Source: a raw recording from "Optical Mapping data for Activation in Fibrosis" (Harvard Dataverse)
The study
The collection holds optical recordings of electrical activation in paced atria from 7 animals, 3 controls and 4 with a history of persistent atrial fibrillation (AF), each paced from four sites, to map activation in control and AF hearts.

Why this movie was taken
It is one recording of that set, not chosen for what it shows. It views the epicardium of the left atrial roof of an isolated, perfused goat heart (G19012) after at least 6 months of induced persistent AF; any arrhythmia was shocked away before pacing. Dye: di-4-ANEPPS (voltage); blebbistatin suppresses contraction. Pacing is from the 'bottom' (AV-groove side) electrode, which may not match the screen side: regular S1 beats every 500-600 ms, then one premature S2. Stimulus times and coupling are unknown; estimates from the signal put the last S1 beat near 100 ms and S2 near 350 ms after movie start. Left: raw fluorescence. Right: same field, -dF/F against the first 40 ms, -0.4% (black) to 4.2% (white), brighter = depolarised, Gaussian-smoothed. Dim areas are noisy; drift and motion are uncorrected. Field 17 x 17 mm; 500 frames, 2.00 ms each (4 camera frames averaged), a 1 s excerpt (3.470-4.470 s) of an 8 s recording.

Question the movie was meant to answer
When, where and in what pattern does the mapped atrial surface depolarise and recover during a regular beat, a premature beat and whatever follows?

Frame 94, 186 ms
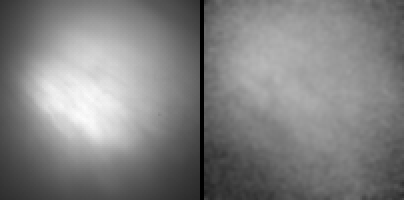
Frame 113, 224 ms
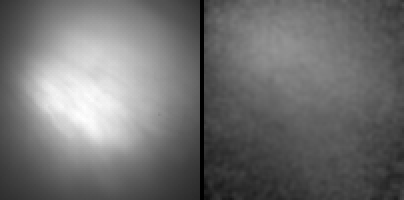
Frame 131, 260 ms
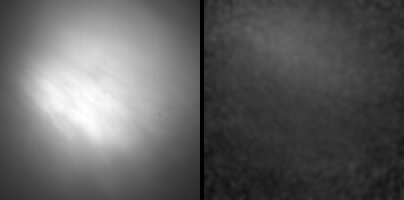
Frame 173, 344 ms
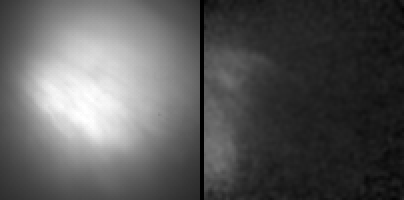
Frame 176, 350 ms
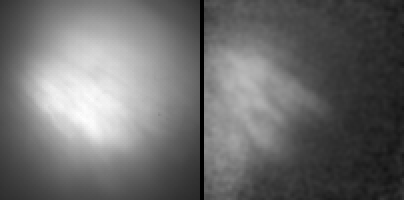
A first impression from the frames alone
A fibre-parallel band with much longer action potentials recovers last after both beats. Seen: after the regular beat (frames 86-152) and the premature beat (frames 213-301) the roof recovers from the lower entry side upward and ends in the same oblique band. The far upper corner also fades before it, so the band has a faster-recovering side both above and below. The notes put half recovery at about 140-144 ms in the band and 84-85 ms in the lower bundles, with firing times only 1-2 ms apart. Inference: activation order cannot explain a lead of about 60 ms. A few milliseconds of firing dispersion through the wall cannot either, so a real difference in action-potential duration is likely. Established knowledge: coupling between neighbouring cells normally evens out repolarisation, so a gradient this large over several millimetres suggests weak side-to-side coupling, a different muscle layer, or different channel expression. It is a candidate site for unidirectional block of an earlier S2.

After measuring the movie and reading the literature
Upper atrial roof stays excited much longer
In one of six goat hearts (one of four with a history of long-lasting atrial fibrillation), a broad patch of the left atrial roof stayed electrically excited about 40 ms longer than muscle 5-8 mm away, in the same place after a regular and an early beat, although the wave reached both within a few milliseconds.

This is one heart, one pacing site and two beats. The decisive tests (other pacing sites, ratiometric imaging, microelectrodes, histology) could not be run, so the cause is open.

The first reader saw the upper roof recover last after both beats and inferred a real difference in action-potential duration. The pixels agree, in 2 of 2 beats. Half-duration (APD50) is about 146 ms in the upper patch, 98 ms in the lower bright bundles and 70 ms in the dim lower-left, and falls to 105-120 ms towards the upper right. The wave reaches these points within about 10 ms. The premature beat, 252 ms later, gives nearly the same map (correlation 0.992).

The shape needs correcting. It is a broad hill, about 9 x 4 mm for its longest tenth, only roughly along the strands, with a fall of about 6-7 ms/mm spread over about 10 mm.

The serious rival is motion, because the recording is single-wavelength and duration follows the brightness gradient (R2 0.73). Position alone fits better, and the brightness gradient then adds only 0.01; the two are entangled. Sideways motion is too small: about 0.03 px tracked, about 0.15 px needed, and an injected 0.22 px is recovered. In pixels of flat brightness APD50 still falls from 141 to 104 ms. The steepest recovery sweeps from 165 to 269 ms. A smooth additive artefact would leave one local scaling of late signal to peak; instead it ranges from 1.10 in the patch to 0.53 in the lower bundles. That test also went partly against a clean reading: local scalings do not match mean ratios, so some smooth extra component exists. Tilt or axial motion may contribute, and the 70 ms edge values are the least safe; about 40 ms is the conservative difference. Six-fold motion correction would cut patch minus lower to 19 ms.

Four-frame averaging and mild smoothing could not create a 40 ms difference, though light from several depths and the short excerpt limit what can be said.

Weak side-to-side coupling is not required: activation crosses the flank without a step at about 0.86 m/s. Regional ionic or layer differences and uneven perfusion or temperature all remain possible. No block occurs here, so the block-site idea is conjecture.

None of five other hearts matches it: APD50 SD 3-10 ms against 21 ms, on both beats.

The matching paper analyses activation only. The nearest paper opened shows about 40% longer action potentials in mouse posterior left atrium; normal sheep showed no regional difference at baseline. What is new is a single case in an AF-history goat roof.

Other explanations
1) In-plane motion as main cause (about 5%). For: brightness-gradient correlation. Against: tracked texture moves about 0.03 px (0.05 px at most in the patch plateau; brief excursions to 0.07-0.08 px), an injected 0.22 px is recovered as 0.22-0.25; the coarse pattern needs about 0.15 px, fine texture allows about 0.01 px. Subtracting measured motion changes patch (20,40) minus lower (70,45) from 48 to 44 ms (S1); at 3x it is 33 ms, at 6x 19 ms, so a large underestimate of motion would matter.
2) Tilt, axial or illumination change with contraction (about 10% as main cause; may contribute, above all at dim edges). For: smooth pattern, single wavelength, slope/ratio mismatch. Against: differing local slopes, sweeping recovery, no undershoot.
3) Late activation: excluded; a few ms only.
4) Drift, saturation, smoothing: drift about 0.25% dF/F or less, no saturation in the right panel; without my temporal smoothing 146.4, 107.5, 97.8, 68.5 ms.
5) Given a real difference (my judgement, untested): regional ionic or layer difference about 50%; perfusion, temperature, dye or blebbistatin gradient about 35%; weak lateral coupling or fibrosis about 10%; other 5%.
6) Depth averaging over two muscle layers could widen the gradient; not testable.

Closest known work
Nearest: PMC4858288 (opened by passages): mouse left atrium, di-4-ANEPPS plus microelectrodes; posterior wall APD about 40% longer and more heterogeneous than appendage, with lower Ito and IKACh. Same: a mapped regional APD difference of similar relative size in left atrium. Differs: healthy mouse, replicated, cause shown. What is left as new: a patch inside the goat roof, after AF, in one heart, cause unknown.
PMC9917890 (opened by passages): sheep left atrium; no significant baseline effect on regional APD, differences only with acetylcholine. Same: large ruminant left atrium. Differs: regional averages, no AF history.
PMC12048301 (opened by passages): pig right ventricle with imposed APD heterogeneity; triggers arise at 15.9 ms/mm APD80 gradient against 1.5 at non-trigger sites. Differs: ventricle, drug-made, APD80; our APD50 gradient lies between.
PMC8496790 (opened): same kind of preparation, conduction only.
PMC7973016 (not opened, search listing only): mouse atrial and ventricular APD heterogeneity as re-entry substrate.
All ten searches were used (the last attempt, a check, returned nothing), so absence from print is not established.

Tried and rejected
Late activation, drift, saturation, smoothing and pixel noise. In-plane motion: tracking with injected-shift control, fine-scale regression, subtraction at 1x, 3x, 6x. Smooth additive artefact: local-slope test, mostly against it but with a slope/ratio mismatch. 'Narrow band' replaced by a broad hill. 'Weak coupling needed' not supported. An AF-versus-control claim is not made: 1 of 4 AF hearts. Not runnable: ratiometry, microelectrodes, other pacing sites, shorter S2, histology.

